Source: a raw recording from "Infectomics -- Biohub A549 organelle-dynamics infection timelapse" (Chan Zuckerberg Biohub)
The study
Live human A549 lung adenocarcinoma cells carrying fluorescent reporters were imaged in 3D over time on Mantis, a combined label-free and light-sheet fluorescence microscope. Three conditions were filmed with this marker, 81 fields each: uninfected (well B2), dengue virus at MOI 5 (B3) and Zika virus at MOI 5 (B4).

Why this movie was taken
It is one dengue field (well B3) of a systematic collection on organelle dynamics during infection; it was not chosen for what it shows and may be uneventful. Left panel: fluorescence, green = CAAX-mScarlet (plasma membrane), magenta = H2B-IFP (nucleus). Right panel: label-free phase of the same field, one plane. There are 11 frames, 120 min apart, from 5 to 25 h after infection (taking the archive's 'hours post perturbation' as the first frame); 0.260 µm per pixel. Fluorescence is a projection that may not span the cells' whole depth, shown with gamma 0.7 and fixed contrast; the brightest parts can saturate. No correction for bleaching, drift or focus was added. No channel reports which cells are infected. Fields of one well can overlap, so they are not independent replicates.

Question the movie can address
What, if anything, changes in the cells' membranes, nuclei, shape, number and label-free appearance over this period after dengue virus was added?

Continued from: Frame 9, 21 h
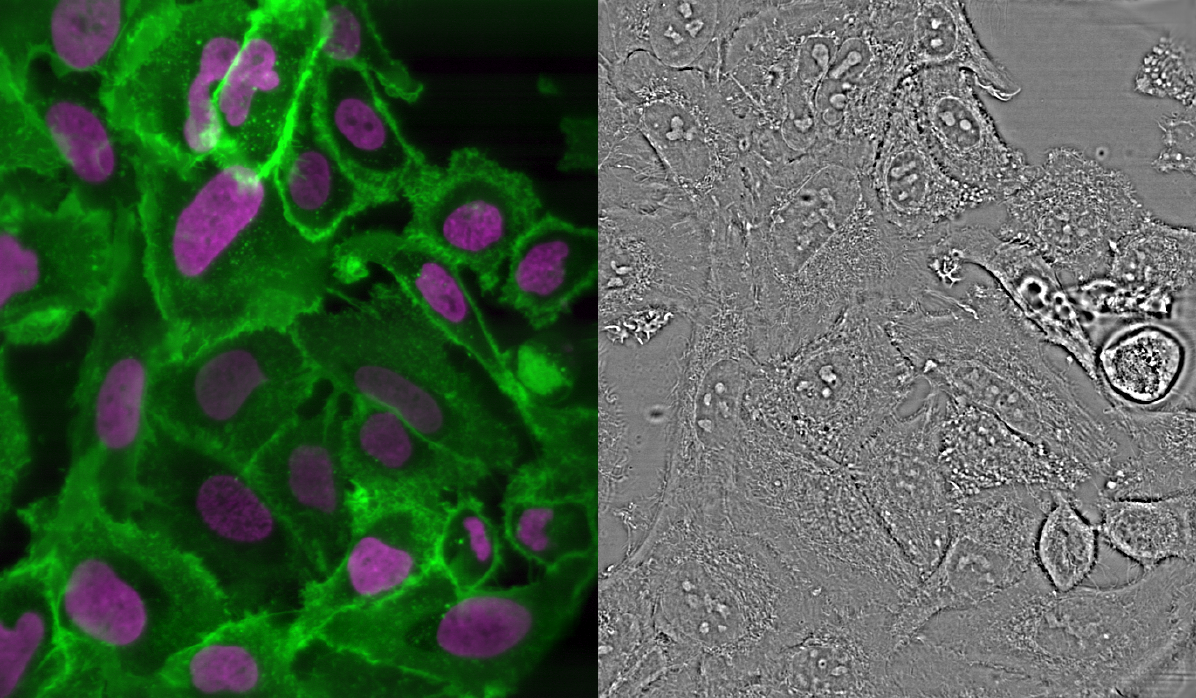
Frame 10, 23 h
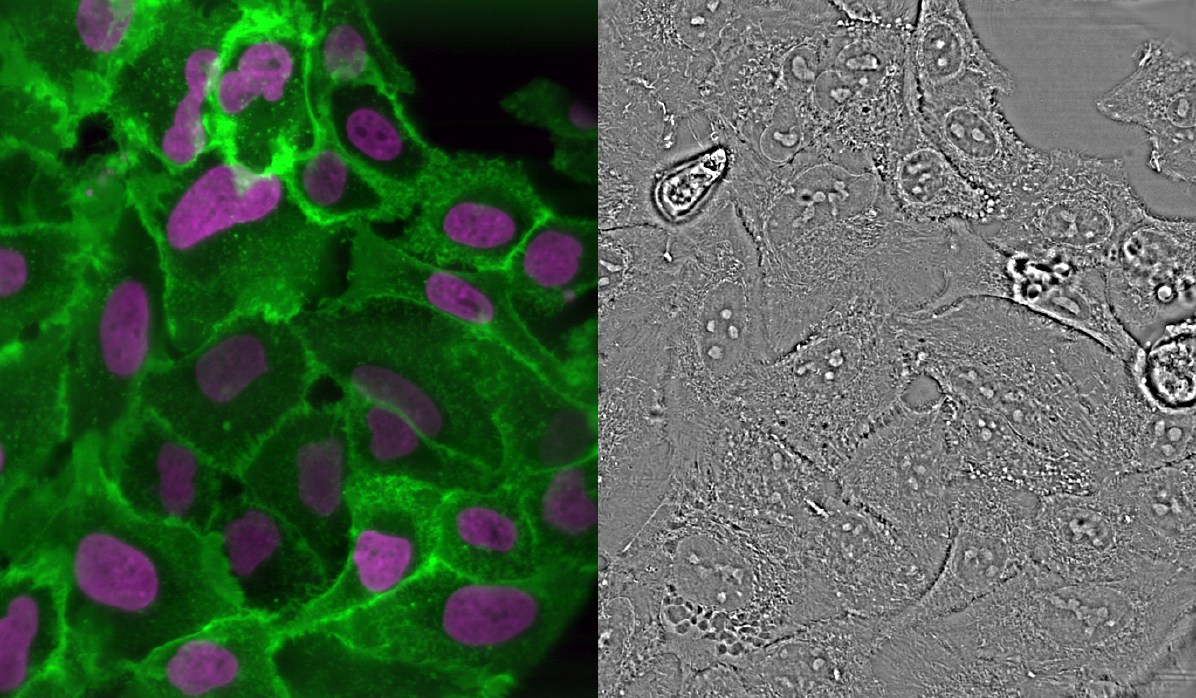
The sheet is both growing and closing. The interior cell with thread-like chromatin at 21 h has probably completed mitosis: two smaller nuclei, each with about 60% of its H2B, now flank the place of that one large nucleus. The two compact cells in the lower part of the sheet have probably become flat daughters with fuller, oval H2B nuclei and nucleoli in phase, which strengthens the division reading from 21 h. The two nuclei in the big edge cell's territory lie about 20 µm apart with a CAAX-rich border between them, so they belong to two cells, probably sisters, and not to one binucleate cell.

Cells have spread across the opening on the opposite side, and the spindle cell has broadened against its neighbours, leaving only small holes. Above, an elongated nucleus has become indented where a CAAX-dense border presses on it, so crowding probably deforms nuclei here.

A refractile body with small H2B specks has appeared over the sheet, probably dead-cell debris. One lower cell has gained a cluster of clear vacuoles beside its smooth nucleus. The related flavivirus Zika can cause ER-derived vacuolation (PMC6971992), but so can macropinocytosis or stress produce vacuoles, and a single cell cannot identify the cause.

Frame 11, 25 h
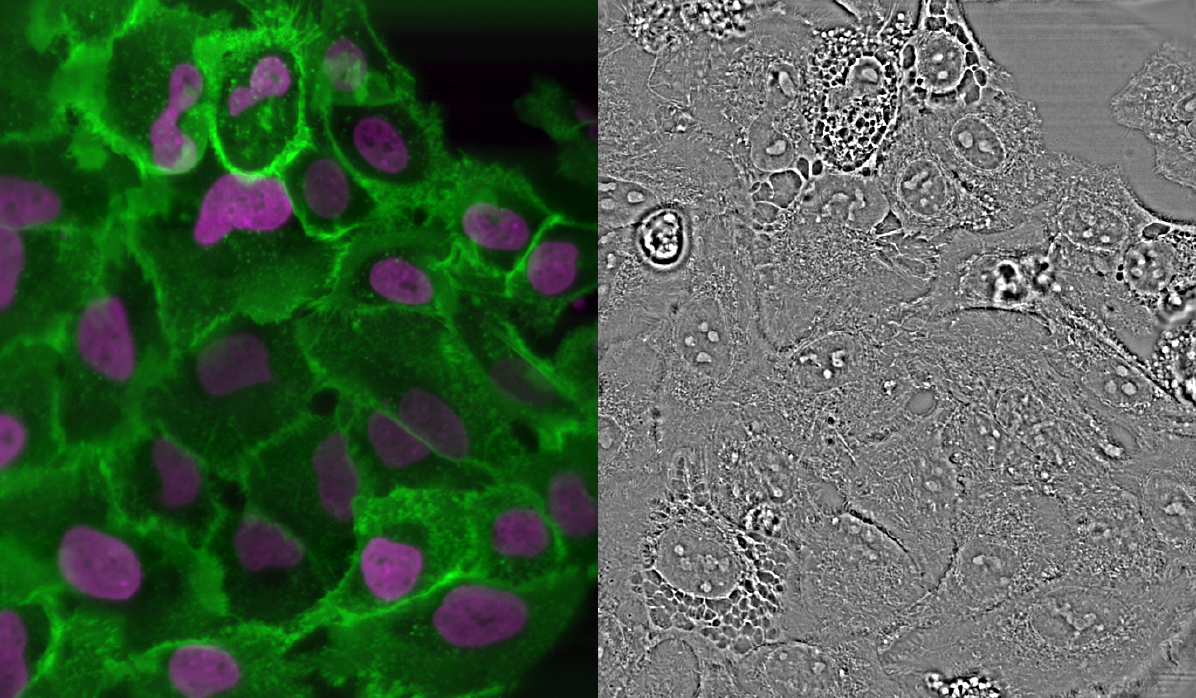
Vacuolation has grown within one cell and appeared in others, the clearest change in living cells so far. In the lower cell that had a small cluster at 23 h, clear, closely packed vacuoles now nearly encircle the nucleus. The cell with the second lobed nucleus, which showed no such vacuoles two hours ago, is filled with them, and the cell beside it and a few neighbours have smaller groups. Most of the sheet is spared.

The vacuoles lack obvious CAAX rims, which makes simple plasma-membrane uptake less likely. The upper cell does hold some CAAX-bright spots, however, and the projection could miss thin rims. Swollen ER or endolysosomes are probable sources. Zika virus makes ER-derived vacuoles of this kind (PMC6971992), and the timing fits dengue infection, but stress could too; a marker of infection is needed to connect them.

These cells remain attached with unfragmented H2B, so vacuolation is not yet death. The heavily vacuolated upper cell now has a smooth, rounded border that fits into its neighbour's curved nucleus. That nucleus was already indented at 23 h, before these vacuoles were visible, so swelling may add to the crowding but did not evidently start it. Elsewhere, the spread sheet persists.

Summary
A549 cells form an adherent sheet in which membrane protrusion, adhesion and cell division shape coverage. CAAX-mScarlet outlines borders and H2B-IFP reports chromatin. Between 5 and 7 h, four rounded cells replaced two angular ones at the edge, by division or arrival, and regained pointed attachments by 9 h. An interior cell probably divided by 9 h, leaving interphase daughters by 11 h. From 11 h, refractile debris lay over the sheet; H2B specks at 13 and 15 h identify probable dead-cell remains. Edge cells advanced into the gap by 15 h, bridged it at 17 h, lost the lower part of that bridge at 19 h, then spread again. Around 17-23 h, several large nuclei gave way to pairs of smaller ones; one nucleus had prophase-like chromatin at 21 h and was replaced by two by 23 h. Two lobed nuclei stayed unfragmented. Vacuoles appeared in one lower cell at 23 h; by 25 h they nearly encircled its nucleus, filled an upper cell and occupied parts of several neighbours. Most cells remained flat, attached and free of obvious vacuoles.

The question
Partly answered. Membrane borders and cell shapes changed throughout through spreading, retraction and contact exchange (11, 15, 21 h). Most nuclei stayed smooth. A few were lobed from 5 h or when they entered view (11, 19 h), so lobing is not a late effect; one became indented at 23 h. Nuclei in view rose from about 22 to 27, but division and migration both contribute, and an uninfected field rose similarly (about 16 to 21). H2B signal dimmed by roughly 40% in both, so that fall is probably bleaching. Deaths were few, with no sheet-wide collapse. The clearest label-free change is late vacuolation in a minority of cells (25 h, beginning at 23 h). Two uninfected fields showed no comparable vacuoles at 23 or 25 h, while another field of the dengue well had a vacuolated cell at 25 h. This makes an infection effect more plausible, but so few fields, one well per condition and unmarked infection cannot establish it.

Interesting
1. Vacuolation is strong but patchy, with heavily affected cells beside nearly normal ones, and vacuoles lack obvious CAAX rims. It could reflect unequal infection, ER or endolysosomal swelling, or stress; Zika is known to cause ER-derived vacuoles (PMC6971992). The vacuoles are clear; their origin and cause are uncertain. Stain for dengue NS3 or dsRNA with ER and LAMP1 markers, and count vacuolated cells across all dengue, Zika and uninfected fields.

2. Two neighbouring cells carry lobed but continuous nuclei (19 h onward), and one becomes heavily vacuolated. They may be sisters of an abnormal division, or separately deformed cells. The lobing is confident and came before the vacuoles; kinship and any link to vacuolation are weak. Image every few minutes, track lineages and stain lamins.

3. A nucleus curves around the rounded, vacuolated cell at 25 h. Swelling may press on it, but the indentation was present at 23 h, before vacuoles were visible there, so crowding may suffice. Confidence is moderate for mechanical contact, low for swelling as its cause. Measure cell volumes in 3D and see whether ablating the swollen cell lets the nucleus recover.

